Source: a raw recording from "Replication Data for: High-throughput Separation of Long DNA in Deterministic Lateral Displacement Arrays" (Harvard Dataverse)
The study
The authors pump stained, purified DNA through PDMS micropillar arrays (gaps 2.8 µm, pitch about 18 µm, row shift 1/50). In DLD, small particles should follow the flow while those above a threshold size are pushed sideways by the pillars. They vary DNA length, concentration and flow speed. There are no cells; motion is passive.

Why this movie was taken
It is one of a series with phage lambda DNA (48.5 kbp) at three concentrations, mixed with a fixed 100 µg/mL of 0.25-10 kbp ladder, at several pressures. Here lambda is at its lowest, 3.7 µg/mL, at 200 mbar (about 1.7 mm/s in the gaps). View: array outlet; sample was fed in along one side beside DNA-free buffer. Two panels show the same region simultaneously, unregistered: left lambda (YOYO-1), right ladder (YOYO-3); sides and dyes are inferred, bleed-through uncorrected. Flow is right to left (inferred). Pillars are unstained. Widefield, 10x, 1.6 µm/pixel; 220 consecutive frames 51.7 ms apart, 50 ms exposure, from 54.28 to 65.61 s of a 120 s recording. Moving DNA is blurred and pattern motion may be aliased. Contrast is fixed separately per panel; brightness cannot be compared between them.

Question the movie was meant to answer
How are the long and short DNA distributed across the array width at the outlet at this concentration and speed?

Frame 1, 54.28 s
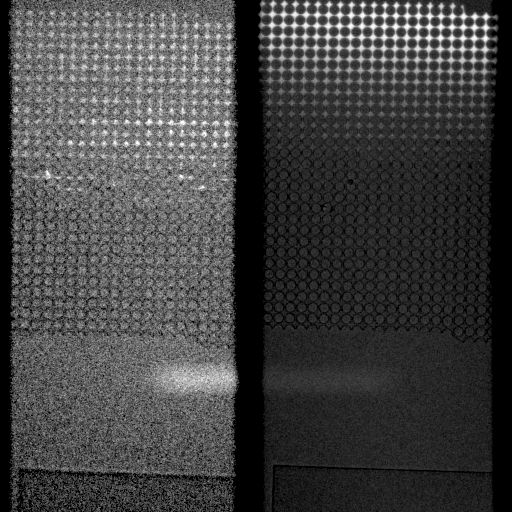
Flowing buffer carries two DNA populations through a forest of pillars: 48.5 kbp lambda coils and a much more concentrated mix of 0.25-10 kbp fragments. Successive pillar rows are shifted slightly, so a small coil weaves with its streamline and keeps its lateral place, while a coil above the threshold size (about 0.6 µm by the usual empirical formula for rigid spheres) is bumped the same way at each row. Relaxed lambda should exceed this and most of the ladder should not, but DNA is soft. At 1.7 mm/s, shear may stretch or squeeze it, and crowding by the ladder could matter too. The movie asks whether size still decides where each DNA leaves.

Here the two are partly separated. Ladder DNA fills the interstices on the sample side, then tapers over several rows, as expected of coils that mostly follow the flow. Lambda is brightest in a few rows near the ladder's fading edge, with isolated beaded streaks farther into the buffer, probably single molecules or small clumps smeared along the flow during the exposure. The lambda-channel signal on the sample side is almost as strong, and it stays nearly level over rows where the ladder falls by almost half. Ladder bleed-through alone would taper with the ladder, so part of this signal is probably lambda that has been displaced little. The lambda band weakens downstream, perhaps from uneven illumination or a passing pulse.

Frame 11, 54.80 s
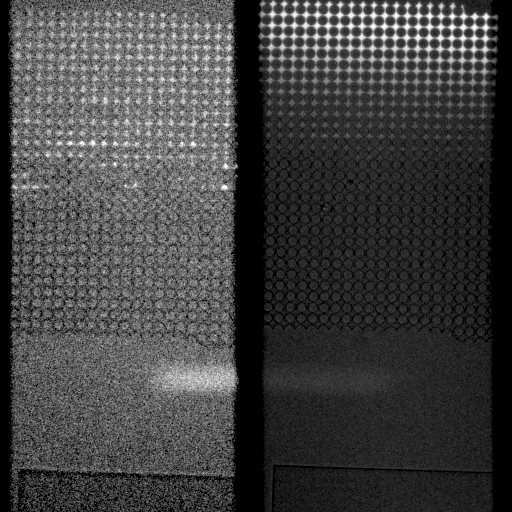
Lambda leaves the array as patches riding on a steadier signal in the same rows, so its delivery is uneven. Bright stretches in the concentrated rows move downstream, and by the end the strongest stretch occupies the buffer-side row of the band, while the neighbouring row toward the sample has dimmed. The downstream weakening noted earlier is therefore better explained by passing patches than by uneven illumination. The patchiness may come from chance clustering of scarce lambda, or from brief trapping and release upstream.

The outlying lambda signals mostly keep to their lanes, advancing about one to three pillar spacings per frame (0.3–1 mm/s if not aliased). That average is plausible because flow fast in the gaps slows in the wider interstices. One outlier stops advancing for about 0.2 s, but drifts roughly half a row sampleward while it fades, and is gone by 54.54 s. It is probably creeping through the slow space between two successive pillars, as DNA stepping with the flow would, rather than being held at one spot; bleaching may add to the fading.

The ladder profile does not visibly change, so the lambda fluctuations are not a shift of the whole sample stream.

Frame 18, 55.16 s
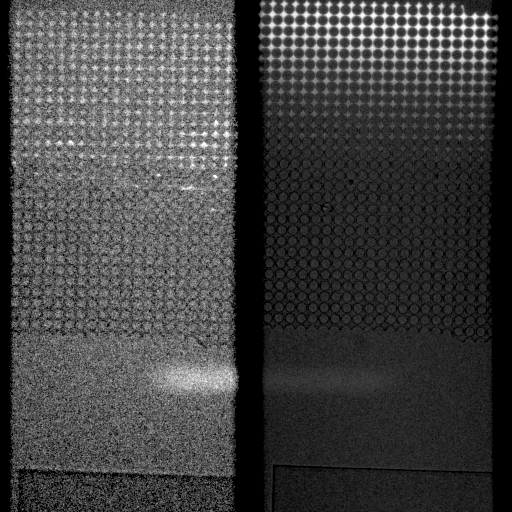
Lambda DNA is still arriving in bursts, and different lambda objects now clearly travel at different speeds. The patch that led in the strongest row leaves downstream, a smaller one behind it advances roughly two to three pillar spacings per frame, and from about 55.0 s a new patch enters. It spans four or five rows around the ladder's fading edge, and its front gains only about one spacing per frame. A burst crossing several rows suggests a loose cloud of molecules, possibly released together upstream, rather than one chain.

Nearer the buffer, one bright object creeps about three to four spacings in 0.36 s (under 0.2 mm/s), so the earlier range of outlier speeds was too narrow. Another makes no progress along the flow from 54.85 to 55.11 s, but drifts about a third of a row sampleward as it fades, and is gone by 55.16 s. Sampleward is the direction in which undeflected DNA steps between lanes, so this is probably a slow passage between two pillars rather than simple snagging. The creeping object may be a clump or long coil dragging on pillars or near a wall; bleaching could contribute to the fading.

The ladder profile does not visibly change.

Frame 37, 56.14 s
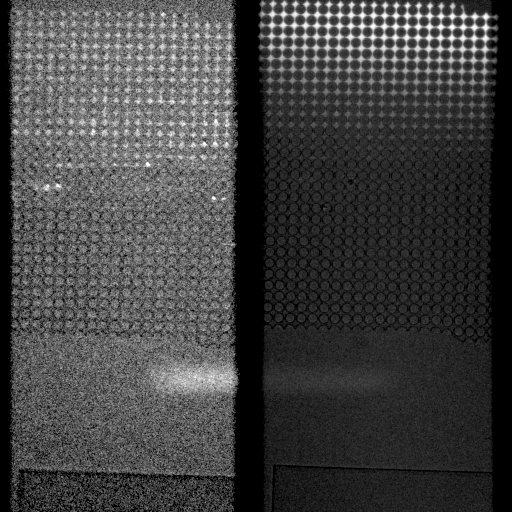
Lambda keeps reaching the outlet in bursts that follow the same few lanes, so its flux fluctuates far more than its lateral position. The multi-row patch that had just entered sweeps across and reaches the downstream side by about 55.6 s. It has largely thinned by 56.14 s, when new bright stretches are entering in some of the same rows near the ladder's fading edge.

The creeping object nearer the buffer speeds up without leaving its lane, from under 0.2 mm/s earlier to roughly 0.3 and then 0.5–0.6 mm/s by 55.63 s. That supports transient drag, probably a clump or long coil sliding off a pillar or away from a wall, over a permanently slow particle. A second object in that lane, present by 55.83 s, covers about two spacings per frame (near 0.7 mm/s, if not aliased). Sharing a lane at different speeds suggests that lateral position here is not set by momentary speed.

The ladder profile stays steady, so uneven lambda delivery, not a shifting sample stream, remains the better explanation.

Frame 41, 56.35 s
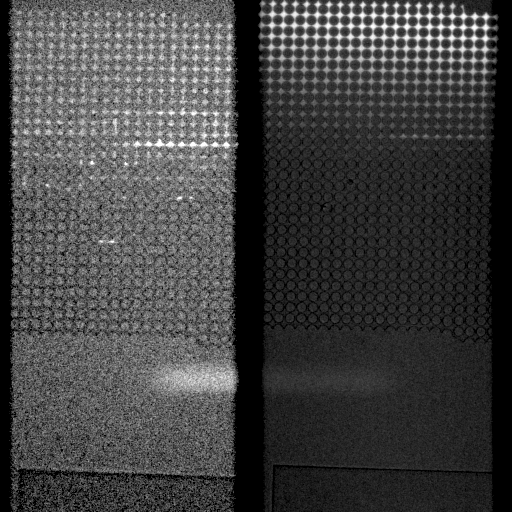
Lambda DNA now arrives in its densest burst so far, concentrated almost entirely in one lane at the ladder's fading edge. From 56.19 s the bright stretch lengthens by roughly two spacings per frame, reaching nine or ten (about 170 µm) with its tail still upstream. Stained lambda is only about 20 µm long fully stretched, so even with motion blur this is probably many molecules, perhaps loosely entangled, released together. A weaker stretch advances about three rows toward the sample.

The ladder channel gains a faint line advancing in the matching row. Bleed-through contributes, but the line is about three times stronger, relative to lambda, than the ladder-channel signal of the isolated objects seen nearer the buffer. Some ladder is therefore probably travelling with the burst, or its lambda has taken up ladder dye.

Beyond the band, one object covers about three spacings per frame (near 1 mm/s) in the farthest buffer-side lane, while another, about four rows sampleward, makes one. Both hold their lanes, again separating lateral position from momentary speed.

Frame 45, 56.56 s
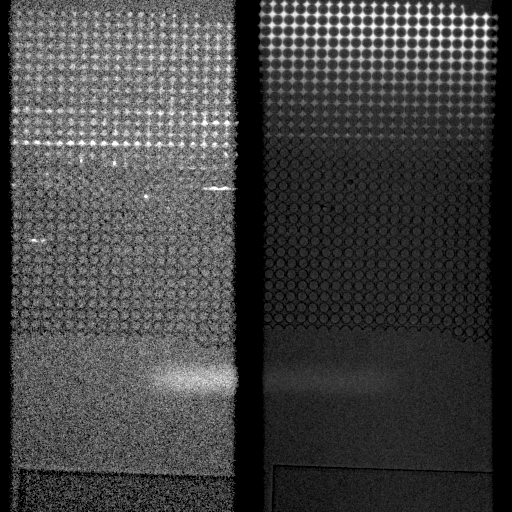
Lambda DNA is spreading along its lane as the dense burst crosses the outlet. Its front covers about three spacings per frame (near 1 mm/s, if not aliased), faster than before, and leaves the view while its tail is still upstream. By 56.56 s the lane is lit across the full width but more weakly, so the burst is probably a loose cloud pulled out by unequal molecular speeds. A row about two sampleward brightens upstream as another stretch enters.

Nearer the buffer, single objects stop and start. The farthest outlier slows to about 1.5 spacings per frame. The one four rows sampleward makes three single-spacing steps, then pauses as a compact spot. A small mark just beyond the band makes no progress along the flow; it sits between two lanes, so it is probably DNA caught in the slow space between successive pillars.

A new streak roughly 45 µm long enters from 56.50 s, probably stretched by motion blur or containing several chains. Its matching ladder-channel line is only about a third as strong, relative to lambda, as the burst's. In the streak, well outside the ladder stream, bleed-through is enough; in the burst, ladder or ladder dye probably travels with the lambda as well.

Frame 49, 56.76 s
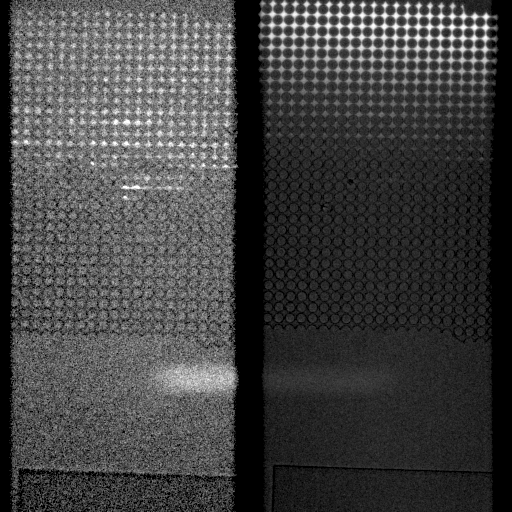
The dense lambda burst is draining from its lane, and a broader, weaker cloud is arriving behind it. By 56.76 s only the downstream end of the lane holds the old burst; behind a dim gap, a new stretch is advancing. The patch two rows sampleward stays compact while crossing at about 0.6 mm/s on average, and lambda also enters rows just buffer-side, so this release is probably spread over several lanes.

The streak nearer the buffer advances about two spacings per frame (0.7 mm/s). Its bright head is about as long as each step, as motion blur predicts, which argues against aliasing. Its tail brings it to roughly 100 µm, favouring several chains. It draws level with the stop-and-start object one row away, which gains only two spacings, dimming then brightening again; that dimming is not bleaching. The small mark between two lanes drifts slightly sampleward and is gone by 56.66 s, perhaps after completing a step into the next lane.

The ladder profile on the sample side remains steady.

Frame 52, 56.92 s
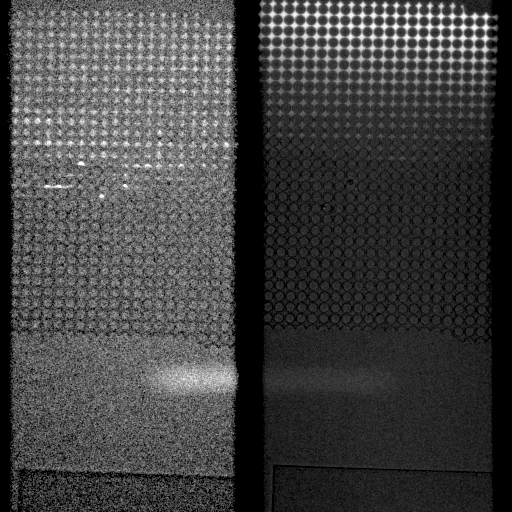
The long lambda streak is coming apart. Its head runs on at two to three pillar spacings per frame (roughly 0.8 mm/s), while its tail thins and falls behind. By 56.87 s a gap separates them, and by 56.92 s a compact spot remains in the same lane where the tail was, having scarcely advanced since the previous frame. This supports several loosely associated molecules, with a rear member probably slowed by a pillar, though a single clump being pulled apart is possible.

One row buffer-side, the stop-and-start object shows two lobes while moving and contracts to one bright spot when it pauses, as expected if its light is shared between successive interstices. Another object just beyond the band waits, then hops one spacing and brightens, while the newer stretch in its lane closes in from upstream.

In the main lane, the following cloud fills the gap left by the burst. The ladder-channel line moves with the newer stretch and is at least twice as strong, relative to lambda, as in the isolated streak. Bleed-through alone is therefore unlikely to explain it; the ladder profile on the sample side is unchanged.

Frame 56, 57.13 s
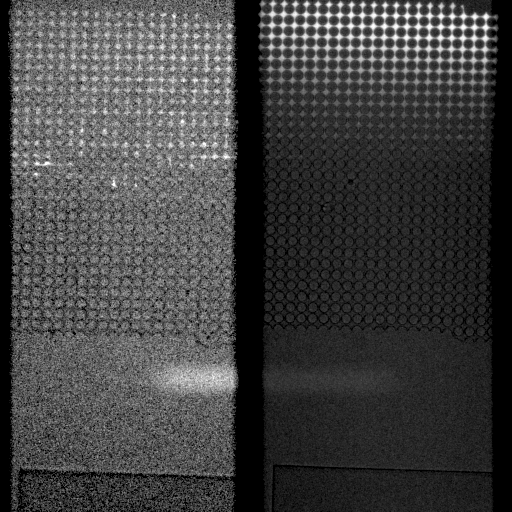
Lambda objects in adjacent lanes are behaving very differently, probably because contact with pillars or with other DNA slows some and not others. The separated streak head runs on at about three spacings per frame (near 1 mm/s) and leaves by 57.07 s. Its former tail makes a single hop, then stops advancing from 57.02 s. By 57.13 s it is drawn out across the flow and has drifted about a third of a row sampleward. It is probably working around a pillar toward the next lane, the direction undeflected DNA would step, rather than being fixed to one spot.

Just beyond the band, the newer stretch catches up with the hopping object, and together they advance only about one spacing per frame. The train shortens as its rear closes in, so faster DNA may be piling up behind, or entangling with, a slow clump. The stop-and-start object speeds up to two or three spacings per frame and fades into a faint streak, too weak to follow by 57.13 s.

The main lane has dimmed, while a new stretch enters about one row buffer-side. The ladder profile is unchanged.

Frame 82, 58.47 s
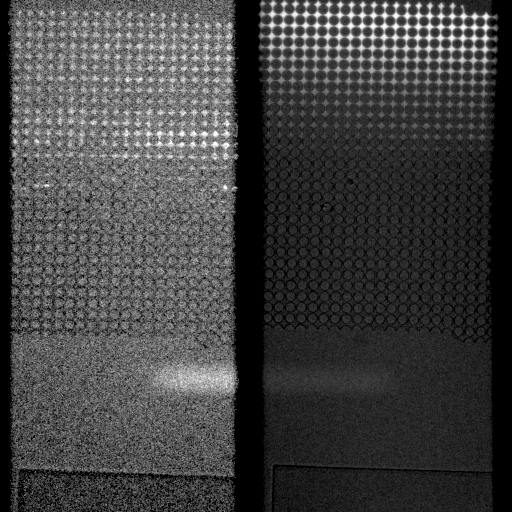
Lambda DNA reaches the outlet in separate bursts, while one displaced object slips back a lane. The former streak tail stays nearly still as it drifts sampleward and fades. A similar spot, two spacings downstream by 57.59 s, lies between two lanes; by about 57.85 s a spot is in the next lane sampleward, and it moves off downstream there. A second spot, between lanes one row farther out at 57.18–57.23 s, also shifts sampleward. Such steps are expected of DNA that is not bumped at every pillar, so some outlying lambda is probably displaced only part of the time.

A dense stretch appears in the main lane at the ladder's fading edge and its front covers about eleven pillar spacings between 57.33 and 57.59 s (near 0.8 mm/s, if the same burst). After weaker multi-row arrivals, a stronger one at 58.47 s fills about eight spacings of that lane and the adjacent sampleward lane, with less in the flanking rows.

In the tail's former lane, another object crosses at roughly 0.4–0.5 mm/s, and a further bright spot enters by 58.47 s. Repeated use of this outer lane suggests a reproducible displacement path, perhaps for clumps or larger coils, rather than random straying.

The steady ladder profile again shows that sample stream and lambda supply vary independently.

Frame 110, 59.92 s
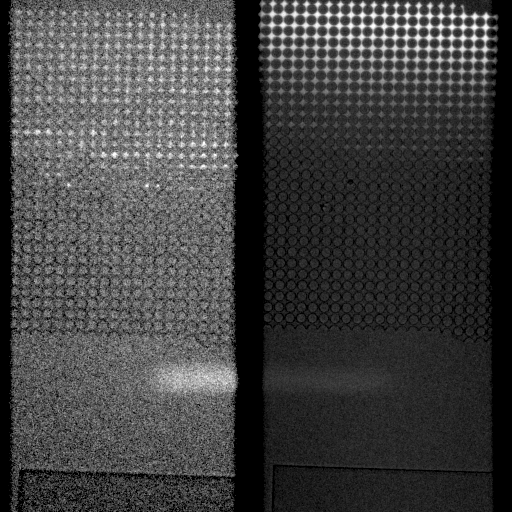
Lambda still leaves in bursts, but the densest burst does not always use the same lane. The 58.47 s burst stays in two neighbouring lanes and is mostly at the downstream end by 58.73 s, as another enters one row buffer-side. By 59.19 s the sampleward lane of the original pair is lit across the view. By 59.92 s, a dense stretch about a dozen spacings long fills the row just buffer-side of the pair, and a shorter one enters the next row. The band's peak thus wanders over about three rows, probably because bursts differ in effective size or in upstream lateral position.

The latest front covers about eleven spacings in 0.26 s (near 0.8 mm/s), like earlier bursts. Roughly three rows farther out, the previously entering object advances as a beaded streak, speeding up from about 0.5 to near 1 mm/s as it crosses; that lane then looks nearly empty before spots reappear, so its traffic is sparse but recurrent.

The ladder profile on the sample side holds. Faint ladder-channel lines move with the bursts and are stronger, relative to lambda, than in isolated objects, so some ladder or ladder dye probably travels with them.

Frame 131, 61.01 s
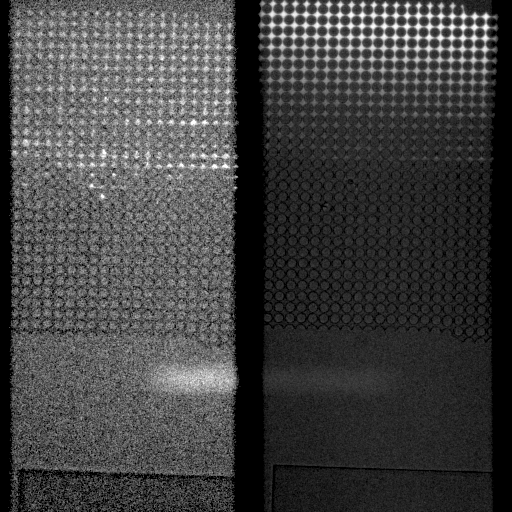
Lambda now leaves in broader bursts, some of which divide between separate lanes. From about 60.28 s a dense cloud spans four to five rows at the ladder's fading edge and sweeps downstream, largely thinned by 60.80 s. Signal also bridges neighbouring rows, so some lambda probably sits in the slow spaces between successive pillars or stretches across lanes. By 61.01 s fresh stretches occupy two buffer-side rows and one row about three sampleward, with dimmer rows between. The peak's wandering thus covers about five rows, wider than the three I gave, probably reflecting mixed effective sizes or histories upstream.

Beyond the band, a compact object enters one lane farther out than the recurrent outer lane and averages one spacing per frame (about 0.35 mm/s, if not aliased). Its neighbour averages about 0.25 mm/s, unevenly. Both trail the bursts in their lanes, as clumps or long coils repeatedly dragging on pillars might. Farther downstream in the recurrent lane, another spot stops advancing from about 60.80 to 60.95 s while it drifts half a row sampleward, probably passing slowly between two pillars as DNA stepping with the flow would.

The ladder profile remains steady.

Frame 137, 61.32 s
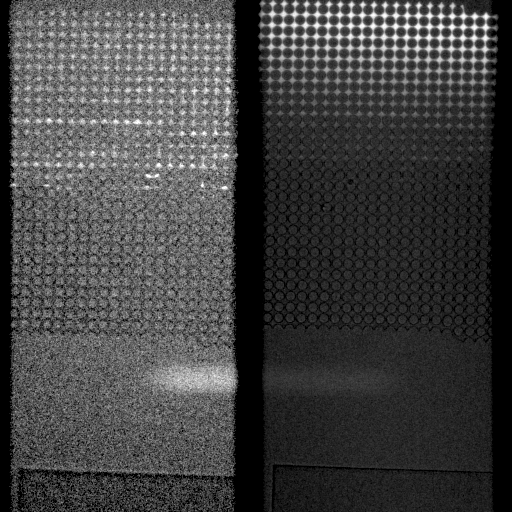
Lambda objects in neighbouring outer lanes now move as a pair, probably because they are parts of one entangled clump or are slowed by the same pillars. From 61.06 s two compact objects enter side by side, one in the recurrent outer lane and one a row sampleward, and both gain about 1.2 spacings per frame (0.4 mm/s). The sampleward one then slows, and by 61.32 s it is a small arc beside a pillar, as DNA wrapping around the post might look, while its partner draws level and dims. More spots enter the recurrent lane behind them.

The farthest-out object stops advancing from 61.01 to 61.11 s, becomes drawn out across the flow and shifts about half a row toward the recurrent lane; by 61.16 s it is too faint to follow. It was probably passing between two pillars, a sampleward step that DNA not bumped at this point would make, although bleaching may have helped it fade. Its former neighbour runs on at about 0.45 mm/s and reaches the downstream edge.

Within the band, the sampleward stretch crosses at roughly 0.6 mm/s and its tail enters the view, about ten spacings behind its front. Another stretch follows one row buffer-side, with a weaker multi-row arrival behind, again showing broad lane use. The ladder profile is unchanged.

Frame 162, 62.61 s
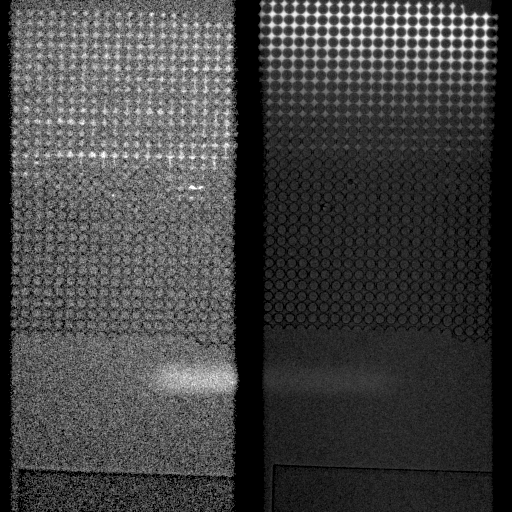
Lambda objects that entered as a pair now separate, which weakens my entangled-clump explanation and favours independent contact with pillars. The partner in the recurrent lane appears to run ahead at about 0.6 mm/s. The arc-shaped object comes free, averaging 0.4 and then about 0.6 mm/s by 61.73 s without changing lane, as expected of DNA sliding off a post.

The outer lane stays busy: spots follow the pair, and by 61.94 s a streak about four spacings long occupies it. It is probably the shorter streak seen near the downstream edge at 62.20 s. A bright, compact object enters the same lane at 62.40 s and gains only about one spacing per frame.

Within the band, a lull gives way to a burst split between lanes three rows apart. The sampleward part enters by 62.20 s and has mostly thinned by 62.61 s, while the buffer-side lane is lit across most of the view. Such repeated splitting suggests a mixture of effective sizes or upstream histories. The ladder gradient holds.

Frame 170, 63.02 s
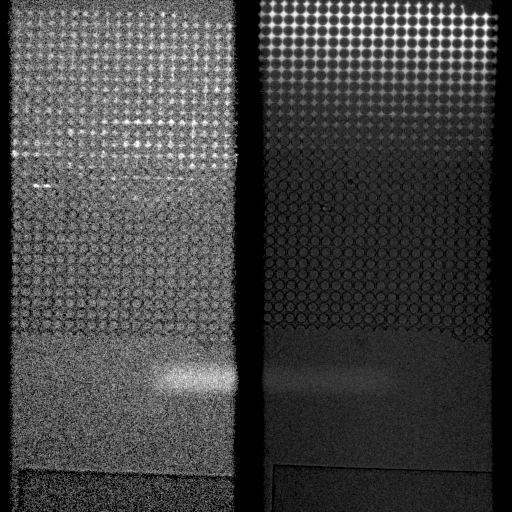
Lambda now arrives as the broadest burst described so far. It enters from about 62.66 s over the rows at the ladder's fading edge and widens until, by 63.02 s, it covers about five rows clearly, with fainter streaks two to four rows farther toward the buffer. The densest sampleward stretch advances about 2.3 spacings per frame (0.8 mm/s) while the older buffer-side lane drains. A cloud this wide probably mixes single coils with larger associations that were displaced differently upstream.

The compact object in the outer lane speeds up from about 1.3 to 2 spacings per frame (0.45 to 0.7 mm/s), as DNA freed from pillar drag would. Its light splits between neighbouring interstices, as expected when it moves during the exposure.

It keeps its lane for about 14 spacings. I leaned too heavily on such lane-keeping: with a 1/50 shift, even undeflected DNA should change lanes only about once per 50 pillars, so outlet position is better evidence of displacement. The ladder gradient is unchanged.

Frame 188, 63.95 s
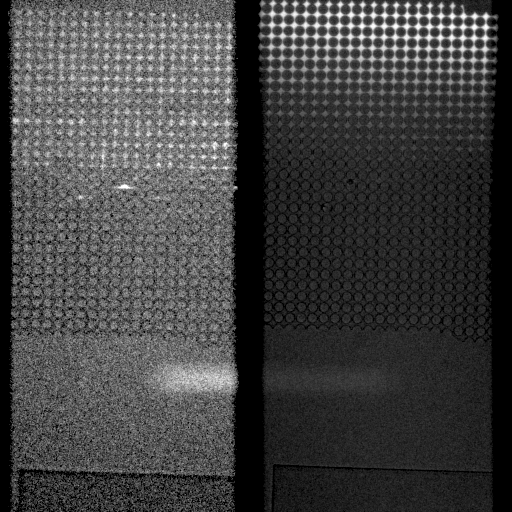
The broad lambda burst drains unevenly, but not because outer lambda is always slower. Toward the sample, stretches cross at about 0.6–0.8 mm/s. The patch in the band's outermost row creeps at about 0.25 mm/s from 63.33 to 63.48 s, then runs at about 0.7 mm/s. Displacement alone therefore does not fix speed; temporary contact with pillars, or with other DNA, is a likelier brake. By 63.95 s the burst has thinned and a weaker one is entering.

In the recurrent outer lane, a bright object bridging two interstices accelerates from about 0.25 to 0.4 mm/s, then appears as a single peak. A dimmer companion one row farther out overtakes it at roughly 0.5–0.6 mm/s, again favouring independent pillar contact.

About five rows beyond that lane, a compact object seen from about 63.07 s advances one spacing per frame. It then pauses near the downstream edge from 63.28 to 63.39 s, drifting about a third of a row sampleward, and is gone by 63.44 s. It is probably a clump slowed between two pillars; a stained particle is possible. The ladder gradient is unchanged.

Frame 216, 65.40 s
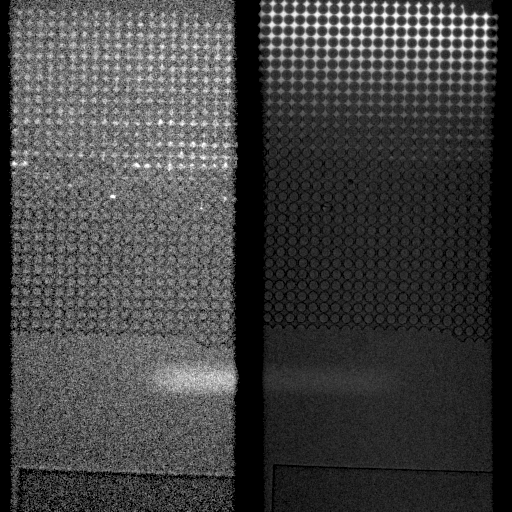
Lambda's outer lane now carries what is probably a dense clump, yet it is among the fastest objects there. As the earlier bright object leaves, a more intense streak follows, speeding up from about 0.5 to about 1 mm/s by 64.42 s. Motion blur explains most of its roughly 65–70 µm length, leaving perhaps 20 µm of body, but its intensity, even when smeared, favours several chains. A large, displaced clump can therefore run freely. Most objects followed in this lane have been faster downstream than upstream, so a cause tied to place, such as a slow spot just upstream or a change in local flow, probably adds to chance pillar contact. The faint matching ladder-channel line moves with the streak at about half its usual strength, relative to lambda, in the dense bursts; here bleed-through is enough to explain it.

After a lull near 64.68 s, a compact object one row farther out creeps at 0.35–0.45 mm/s, while one at the band's edge accelerates from about 0.45 to 0.65 mm/s. By 65.40 s another multi-row burst enters beside the ladder's fading edge. The ladder gradient is unchanged, so lambda remains partly separated but delivered intermittently.

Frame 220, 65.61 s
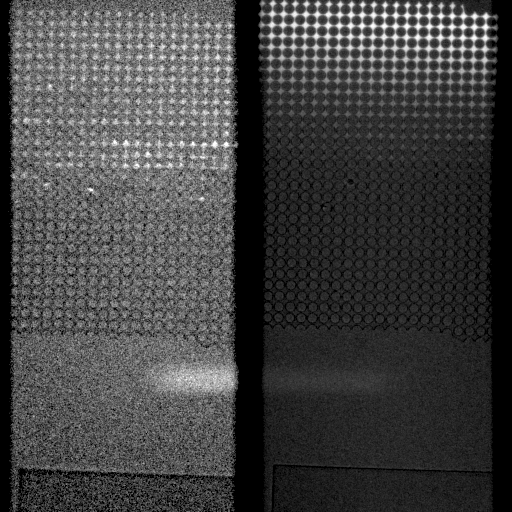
A displaced lambda object now clearly changes lanes, by the same route as one seen at 61.01–61.11 s. The compact outer object advances one pillar spacing by 65.45 s, then pauses for about 0.1 s while it shifts about one row sampleward, drawn out across the flow at 65.51 s, and hops on by 65.61 s. It probably slid between two pillars. Sampleward is the direction an undeflected coil would step, so a soft clump may lose some earlier displacement. Both objects crossed at the same place, beside a small dark particle lodged in the array, so disturbed flow there is another possible cause. An object farther upstream creeps only two spacings (under 0.2 mm/s) without crossing.

The new burst fills several rows unevenly: the front of its brightest row gains about one spacing per frame (0.35 mm/s, if not aliased), while its outermost front runs faster, then thins. Light bridging rows again places some lambda in slow spaces between pillars.

The ladder gradient is unchanged. Over these 11 s, the ladder leaves mainly sample-side, while lambda extends several rows farther and peaks intermittently at the ladder's fading edge, with sparse clumps beyond: partial, unsteady separation.

